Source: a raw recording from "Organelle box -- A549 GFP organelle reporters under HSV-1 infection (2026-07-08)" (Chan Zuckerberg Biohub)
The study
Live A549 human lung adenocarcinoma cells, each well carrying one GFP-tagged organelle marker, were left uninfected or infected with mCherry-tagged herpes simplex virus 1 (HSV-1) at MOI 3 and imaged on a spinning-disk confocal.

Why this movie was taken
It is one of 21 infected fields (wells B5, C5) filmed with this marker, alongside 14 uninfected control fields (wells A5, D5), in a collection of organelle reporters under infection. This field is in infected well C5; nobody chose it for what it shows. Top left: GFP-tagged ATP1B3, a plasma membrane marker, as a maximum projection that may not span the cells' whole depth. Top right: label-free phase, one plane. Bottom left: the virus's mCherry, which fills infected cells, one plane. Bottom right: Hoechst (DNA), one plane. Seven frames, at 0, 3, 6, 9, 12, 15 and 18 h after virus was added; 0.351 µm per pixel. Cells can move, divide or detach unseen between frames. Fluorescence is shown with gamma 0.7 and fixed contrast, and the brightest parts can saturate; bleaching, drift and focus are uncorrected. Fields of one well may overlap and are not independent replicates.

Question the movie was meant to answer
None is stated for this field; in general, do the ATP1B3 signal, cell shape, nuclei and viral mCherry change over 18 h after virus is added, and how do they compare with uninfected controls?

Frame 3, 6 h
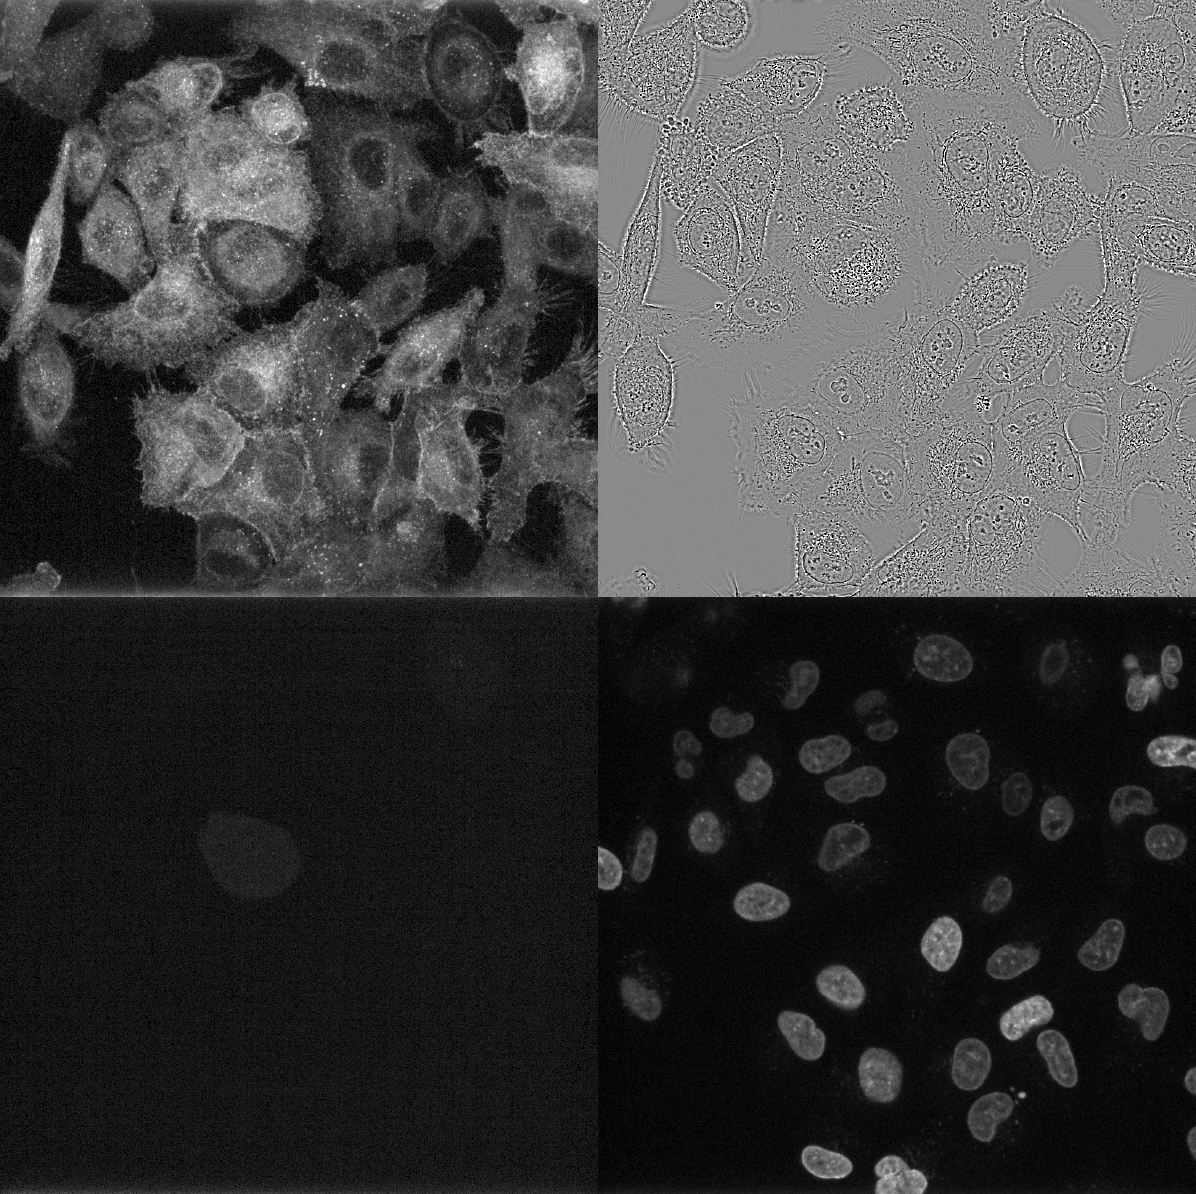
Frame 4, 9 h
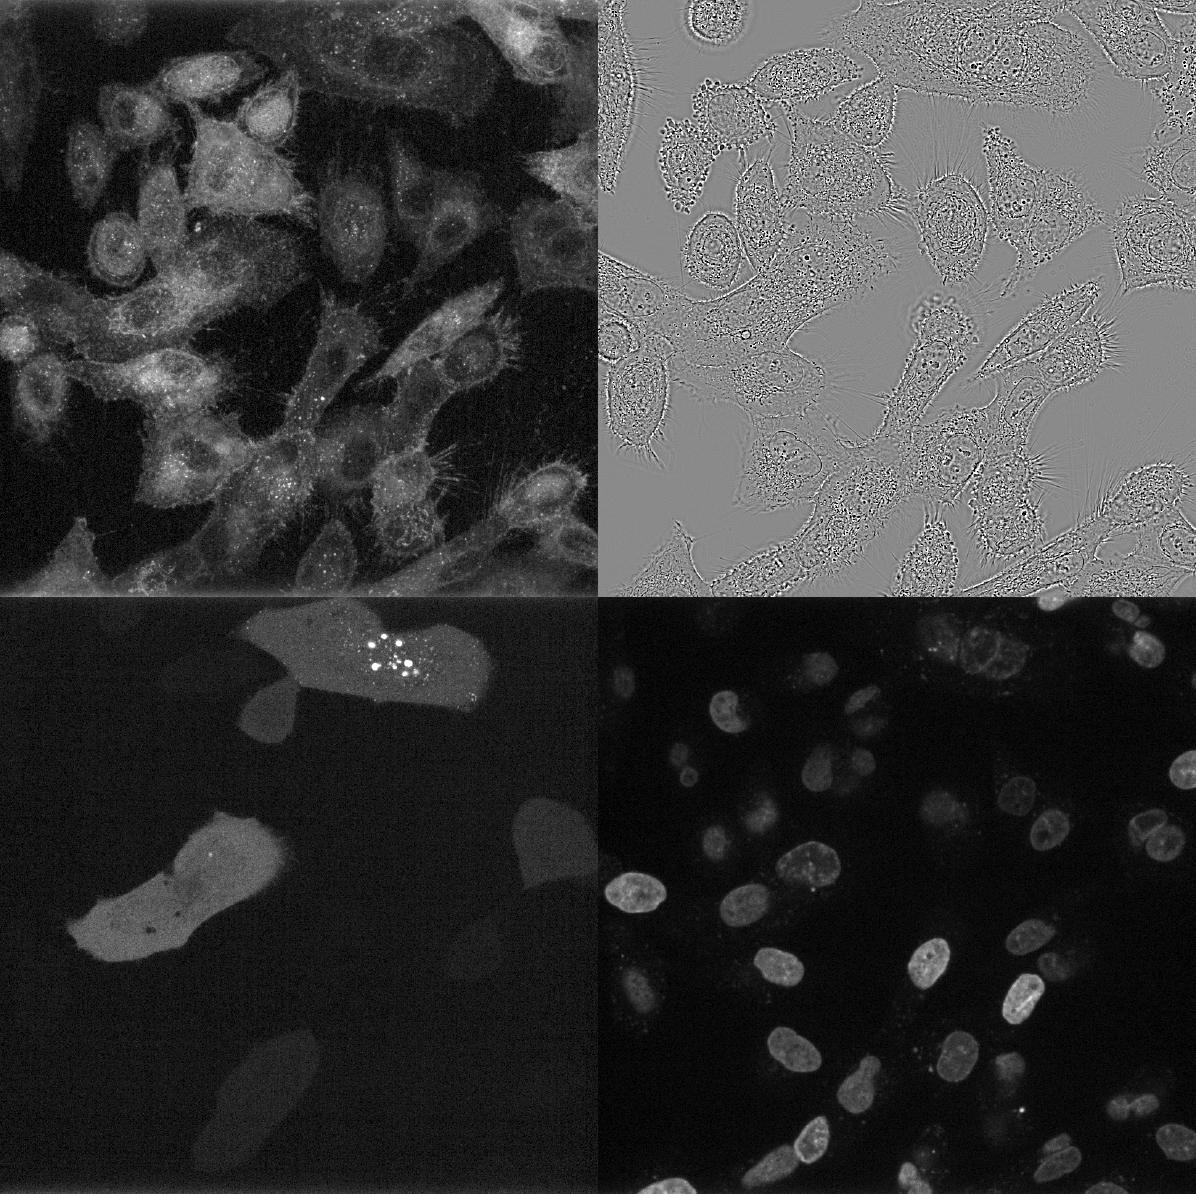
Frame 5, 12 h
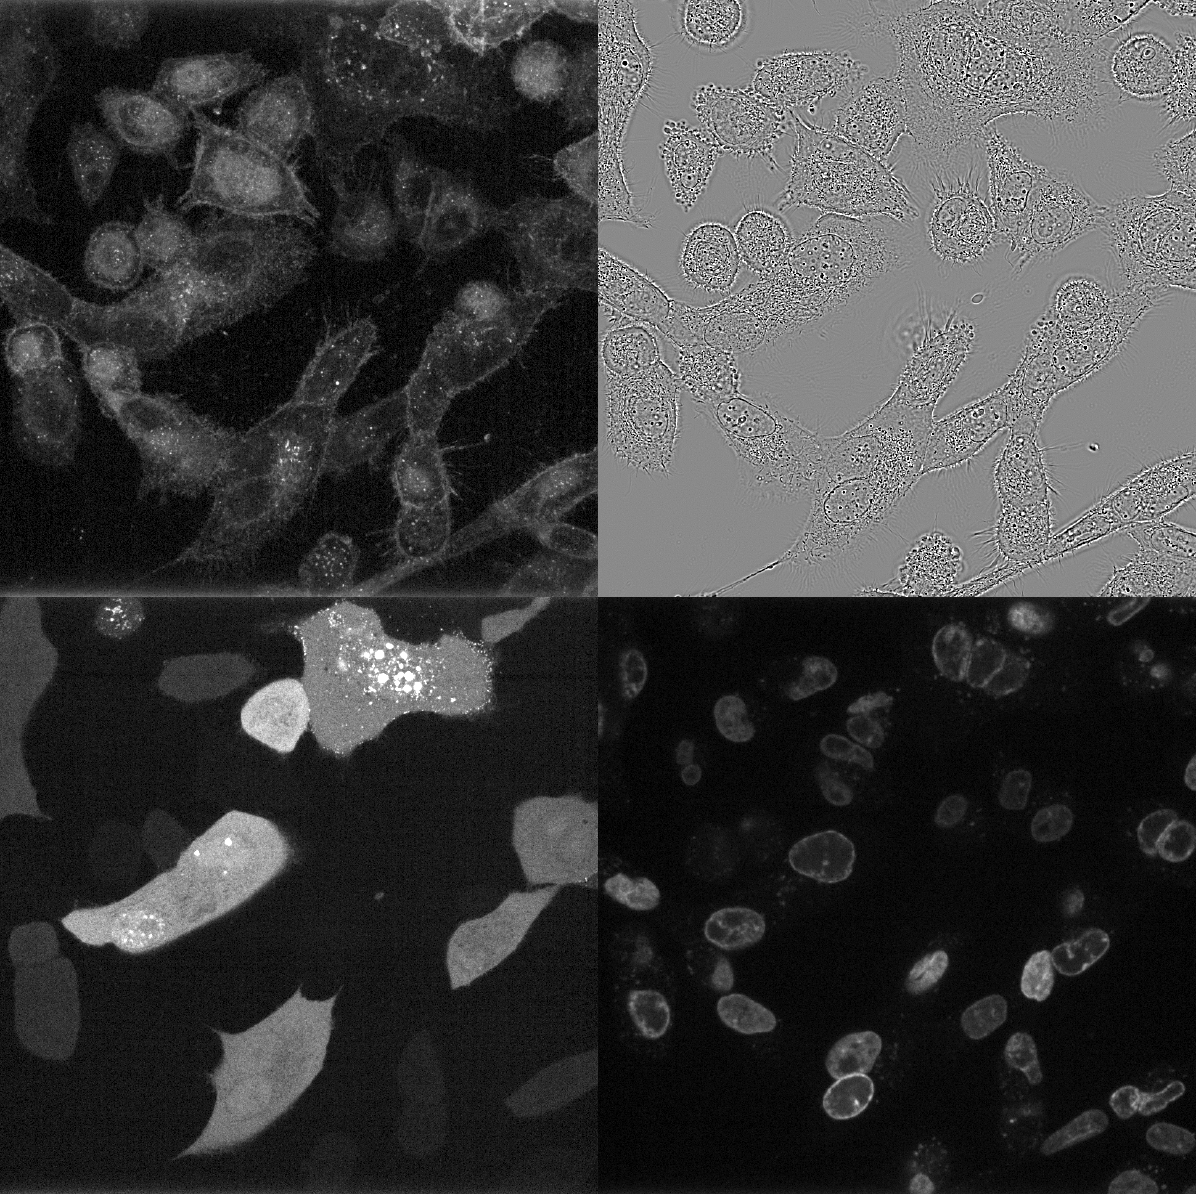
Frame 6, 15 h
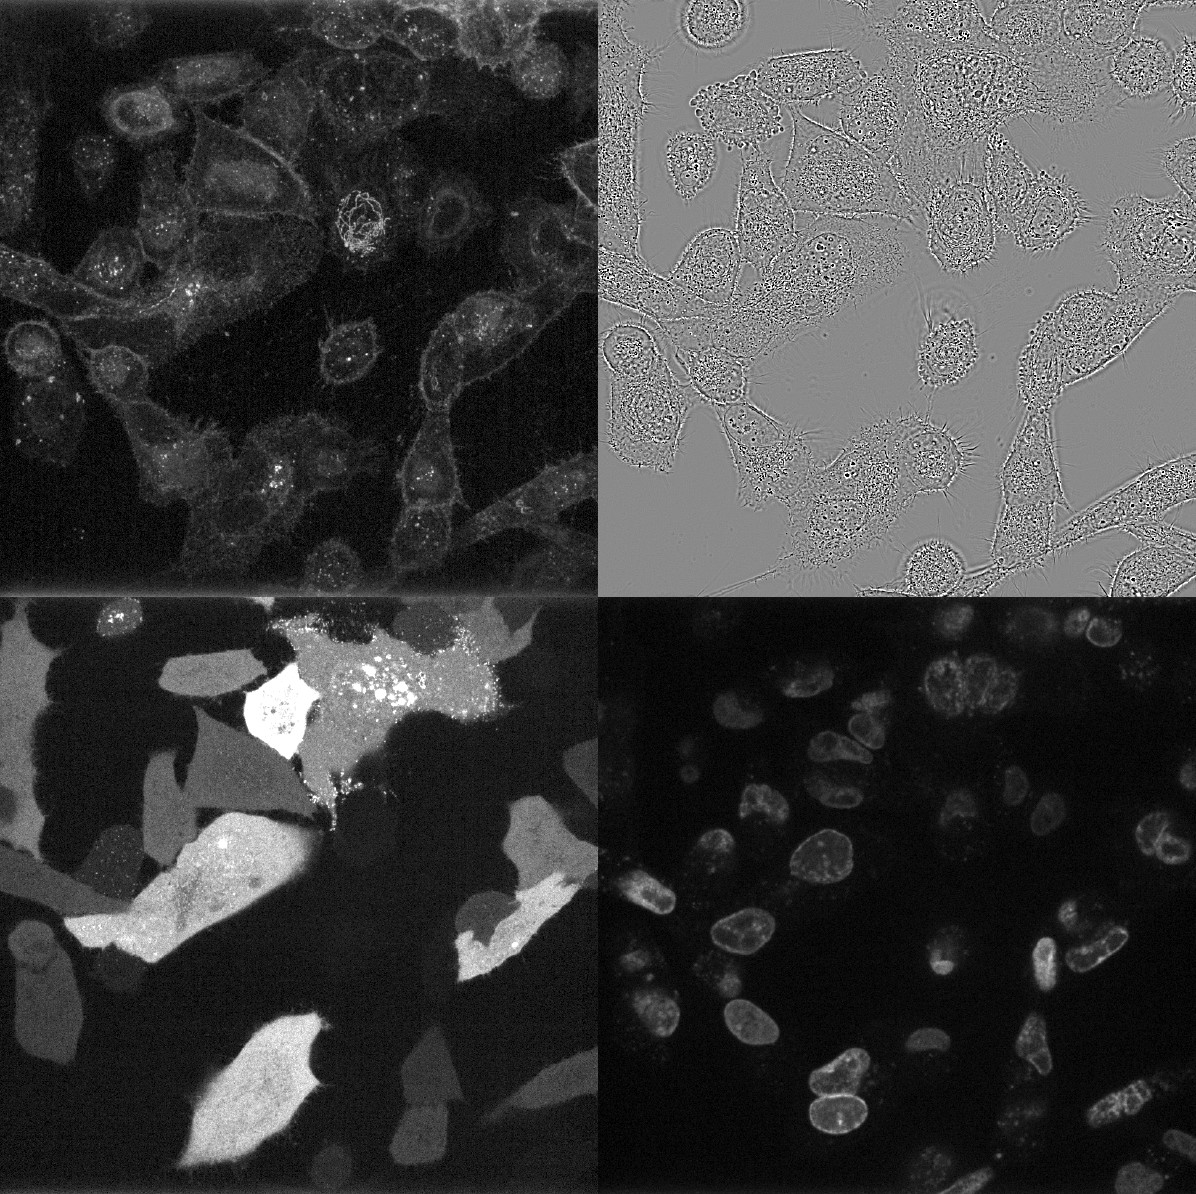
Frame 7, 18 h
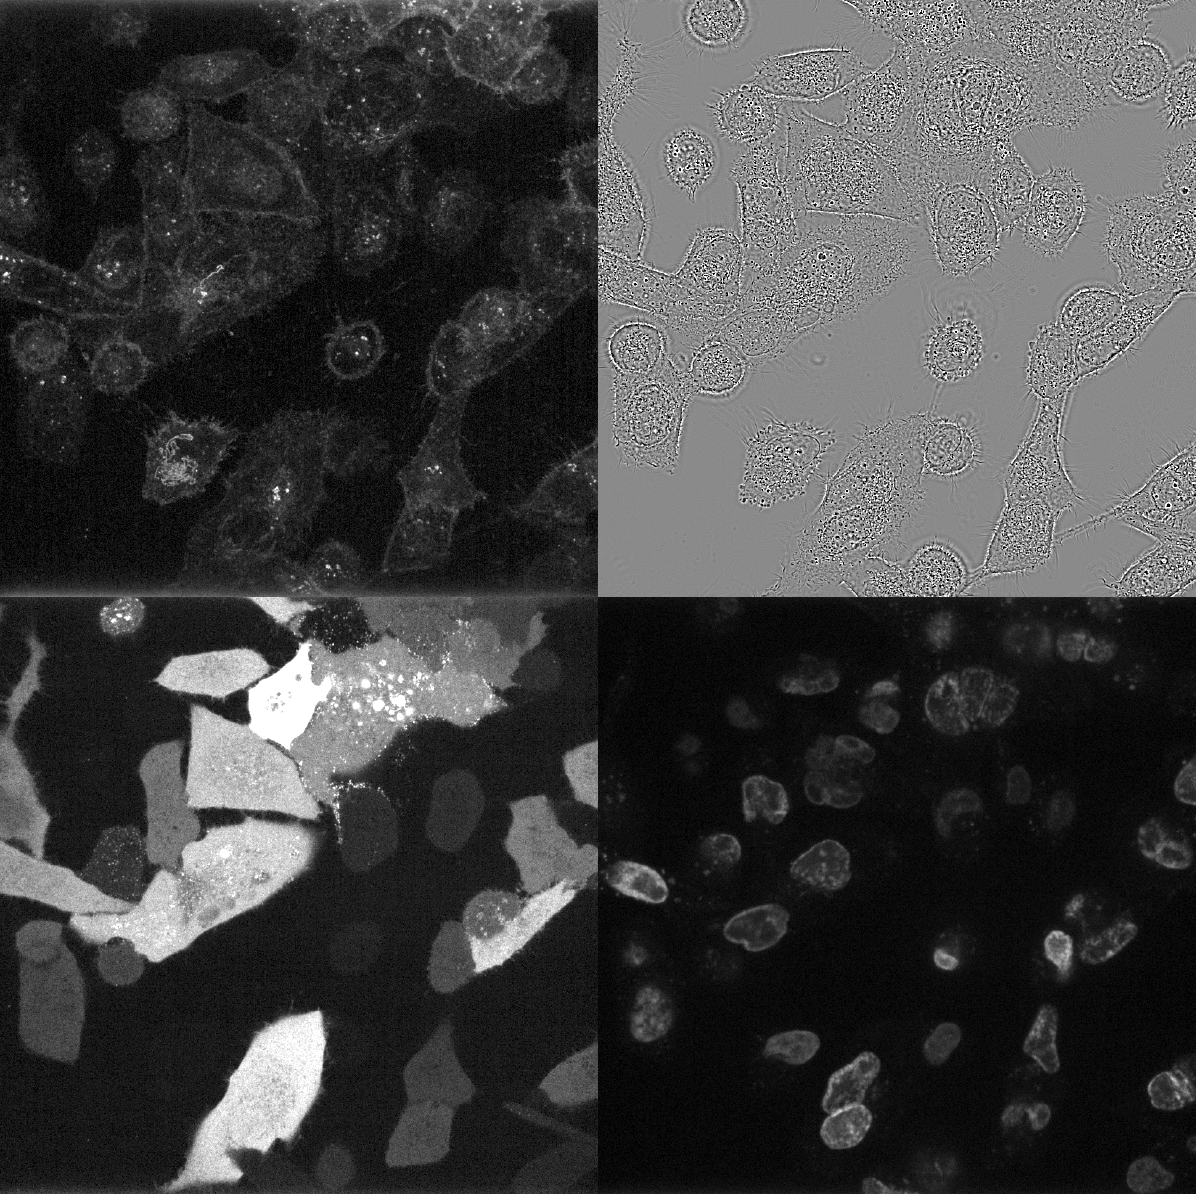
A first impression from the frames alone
MCherry puncta move from a nuclear cluster to the edges of one body and onto adjacent cells. The frames show a few bright puncta near the nuclei at 9 h. At 12 h there are many more and they line the body's edges. By 15–18 h they form a beaded trail along and beyond the process and speckle neighbouring cells. HSV-1 is known to move to cell edges and spread across contacts. The inference is that tagged virus or other tagged cargo leaves along the process or its retraction fibres and is held on the surface. The trail then lies beside a cell below the body that becomes weakly positive at 18 h, which fits local spread but also a slow primary infection.

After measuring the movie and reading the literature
Viral red dots reach cell edges and neighbours
In one fused, herpes-infected cell mass, bright red dots first sit mainly over the nuclei, and hours later small dots also appear at its edges and on touching cells, which resembles known herpes particle clustering, but what the dots are, and whether they infect neighbours, is untested.

HSV-1 builds its capsids in the nucleus and sends particles to the cell surface, often to edges and contacts. The question is whether one multinucleate A549 body in this field shows that, and whether its red dots infect the neighbours. The decisive tests cannot be run: there is no capsid, envelope or lysosome label, and frames are 3 h apart.

The dots are real to the eye. At 9 h the body holds a handful of large mCherry blobs overlapping the Hoechst outlines of its nuclei. By 12 h there are several times more puncta, some on the rim, and at 15-18 h beads extend past the lower process and dots sit on a dark cell above. At 18 h, 21 of 31 beads in a window lay within 2.5 µm of the lower cell's outline.

Edge enrichment, however, is not established by number. My first measurement failed its control. A stricter one found 1, 0, 6 and 11 rim puncta at 9, 12, 15 and 18 h and none in eight diffuse cell-frames, but rim density stayed below interior density, and three of seven punctate bodies had 0-1 rim peaks. 'Move' is also too strong: nuclear blobs remain throughout.

The spread claim came out against. The cell under the trail is weakly positive at 15 h, when the trail is first seen, not first at 18 h. mCherry first appeared 6-9 h after virus was added, so this trail is unlikely to be the cause. Another cell near dots stays negative at 18 h, and one without a bead trail turns positive. Across four fields, 38 new positives were no nearer to bright puncta than 77 cells that stayed negative (69 v 59 µm, p = 0.72).

Punctate bodies recur in two of three other infected fields; one is nearly all diffuse. No mCherry-filled cell appears in two controls, which hold only stray peaks. mCherry is a single plane, so projection cannot create the dots, though focus can add or hide them.

The best explanation, at about 55%, is virus-derived structures collecting at edges and contacts. Bergeman et al. (PMC10883806) showed this with dual-labelled HSV-1, including transfer to a neighbour followed by infection. Here mCherry is described only as filling cells, and brighter cells lack puncta, so vesicular mCherry, migrasome-like beads and aggregates stay open.

What is left as new is only the A549 setting of one body. Capsid and envelope labels with minute-scale imaging would decide what the dots are.

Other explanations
1. mCherry in lysosomes, autophagic bodies, vesicles or migrasome-like beads on retraction fibres (about 30%). For: some puncta look ring-shaped, fibres are visible in phase, mCherry survives in lysosomes (established knowledge). Against: the biggest blobs overlap nuclei; red and green dots mostly looked separate (not quantified).
2. Aggregated mCherry protein, with edge dots being fragments or blebs (about 10%). For: large saturated nuclear blobs; misplaced VP26 tags aggregate in nuclei. Against: brighter diffuse cells lack them.
3. Filter or focus artefact. True of the first edge count. Unlikely for beads and dots on dark cells, which are visible in the raw frames, but one plane leaves focus uncontrolled. The remaining 5% covers this and causes not listed.
4. Local spread from puncta. 38 newly positive nuclei lay a median 69.2 µm from the nearest bright spot and 77 still-negative nuclei 59.2 µm (p = 0.72). By field: main 30.9 v 49.3 (p = 0.26), C5_9 64.7 v 89.4 (0.80), B5_8 101.9 v 67.8 (0.18), B5_7 69.0 v 61.4 (0.78). New positives were nearer to any positive cell (11.3 v 17.2 µm, p = 0.001), but density and positive area confound this and cells were not tracked.

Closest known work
PMC10883806 (passages opened), Bergeman et al. 2024: HSV-1 with mRFP-VP26 and gM-pHluorin. Same: nuclear signal, then puncta at the periphery and contacts, growing over hours, and clusters passed to neighbours on thin projections. Its Fig. 10 caption describes a cluster handed to an uninfected cell; the text puts transfer at about 14 h and nuclear capsid signal about 4 h later. Differs: dual-labelled virus, Vero, PK15, Panc-1, MRC5 and REF cells, exocytosis seen directly, 60 s confocal imaging for spread; here A549, undefined mCherry, 3 h frames, one multinucleate body. What is left as new is only the setting: A549, and beads coating one neighbour of one multinucleate body.

PMC3432071 (passages opened): wrongly placed VP26 tags form nuclear aggregates; resembles the large blobs, but the tag here is unknown.

PMC10456791 (passages opened): HSV-1 glycoproteins and particles in tunnelling nanotubes; no such tube is proved here.

PMC12510583 (passages opened): review of virus-induced migrasomes, citing HSV-2 virions in migrasomes from HaCaT cells; nearest match to beads on retraction fibres, but a different virus and isolated migrasomes.

PMC5923088 and PMC6997773 (abstract openings only): HSV-1 in microvesicles, and virions reaching the ends of processes in oligodendrocytic cells.

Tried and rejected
Difference-of-Gaussians edge enrichment: rejected after a diffuse cell gave the same edge spots. First automatic outlines: included neighbours, replaced by hand outlines. Strict rim test: insensitive, and it did not show rim density above interior density. Puncta in dark areas: about 4-20 per 10,000 µm² from 9 h in most infected frames (0.5 in B5_8 at 9 h) and 0-1 in controls, but edges of faint cells contaminate it (24 peaks at 6 h in the main field, where no puncta are seen). Trend of dots on the dark cell from 12 h: dropped, cell identity at 12 h is doubtful. New positives near puncta: no effect, low power. A bright filament-like GFP cage on the lower cell at 15 h was noticed but not pursued.

